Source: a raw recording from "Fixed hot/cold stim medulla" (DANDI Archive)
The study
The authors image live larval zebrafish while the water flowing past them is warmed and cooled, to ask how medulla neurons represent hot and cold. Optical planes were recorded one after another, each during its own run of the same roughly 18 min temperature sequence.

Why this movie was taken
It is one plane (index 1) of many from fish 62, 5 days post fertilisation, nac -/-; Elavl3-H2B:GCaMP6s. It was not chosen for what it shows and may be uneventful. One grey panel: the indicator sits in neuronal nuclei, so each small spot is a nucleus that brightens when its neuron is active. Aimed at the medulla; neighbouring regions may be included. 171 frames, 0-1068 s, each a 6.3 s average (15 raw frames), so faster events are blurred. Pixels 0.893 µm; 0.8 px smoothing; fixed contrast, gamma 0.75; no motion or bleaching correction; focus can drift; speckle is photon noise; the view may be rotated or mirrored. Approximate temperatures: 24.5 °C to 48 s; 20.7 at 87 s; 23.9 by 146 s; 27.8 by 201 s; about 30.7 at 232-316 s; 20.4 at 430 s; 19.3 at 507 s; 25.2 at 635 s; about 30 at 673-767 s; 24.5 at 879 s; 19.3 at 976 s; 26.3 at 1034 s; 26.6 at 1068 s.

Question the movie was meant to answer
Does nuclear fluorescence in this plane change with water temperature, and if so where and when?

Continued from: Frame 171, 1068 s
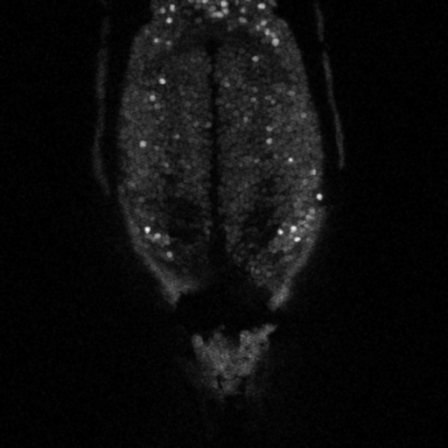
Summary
Larval zebrafish sense water temperature through skin sensory neurons that, in other work, feed hindbrain circuits controlling swimming. Here nuclear GCaMP6s shows small, mostly bilateral sets of medulla neurons joining at different phases of the cycle, while most neurons stay dim. A compact trio and the oblique chain across the midline fire in all three coolings (50-101, 377-515 and 905-986 s, with a first flare at 879 s). They start only near or below 25 °C, continue while the water is held cold, and shut off within about 20 s of rewarming each time. A group at the gap edge, toward the cerebellum, joins in only the second cooling (from 352 s). On both warm plateaus neurons beside the dark arc, at the spinal-cord end, brighten (239-316 and 691-760 s) and outlast the heat by tens of seconds. Brief shared bursts near 132, 609, 829 and 1011 s probably reflect swimming or arousal; their nuclear calcium clears in about 20 s. Together, neurons appear to combine temperature, its direction of change and behavioural state.

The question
Yes, for a minority. About 20 of some 340 bright nuclei, including trio and chain, rise in all three coolings, and they switch on or off while the tissue looks steady (44-57, 509-528, 898-910 and 986-993 s). About 15, mostly beside the arc, are brighter at 30 °C than at 24 °C on both plateaus, although the tissue beyond the gap keeps much the same shape at both temperatures. Focus does drift with temperature, to a deeper plane in the cold, and other planes of this fish show temperature-linked changes in appearance too. Cells seen only near those shifts are therefore unreliable: one gap-side neuron follows the plane rather than the water, and the gap-edge decline after 452 s is partly focus. Cold, cooling and thermal history cannot be fully separated.

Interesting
1. The trio and chain depend on thermal direction. They are intense by about 22.5 °C while cooling and hold near 19-20 °C, yet fall quiet at 21-22 °C once rewarming begins, in all three cycles. Heating may inhibit them or withdraw their drive. Fairly confident; test with stepped holds and varied ramp rates under depth-corrected imaging.

2. The gap-edge group is intense in the second cooling but dim in the third at a similar plane. It may depend on the hot plateau and long fast ramp before it, or be unrelated to temperature. It is also far stronger on one side, for which a tilted plane is at least as likely as lateralised processing. Low confidence; test by repeating identical ramps with volumetric imaging in several fish.

3. All three rewarmings carry a shared burst near 24-25 °C, but with the water holding, drifting or rising fast, and others occur at 490 and 829 s without warming. Warming may promote swimming that engages these neurons, or the match may be chance. Moderately confident that the bursts include real firing, less so about their cause; test with simultaneous tail recording and, in paralysed fish, motor-nerve recording.

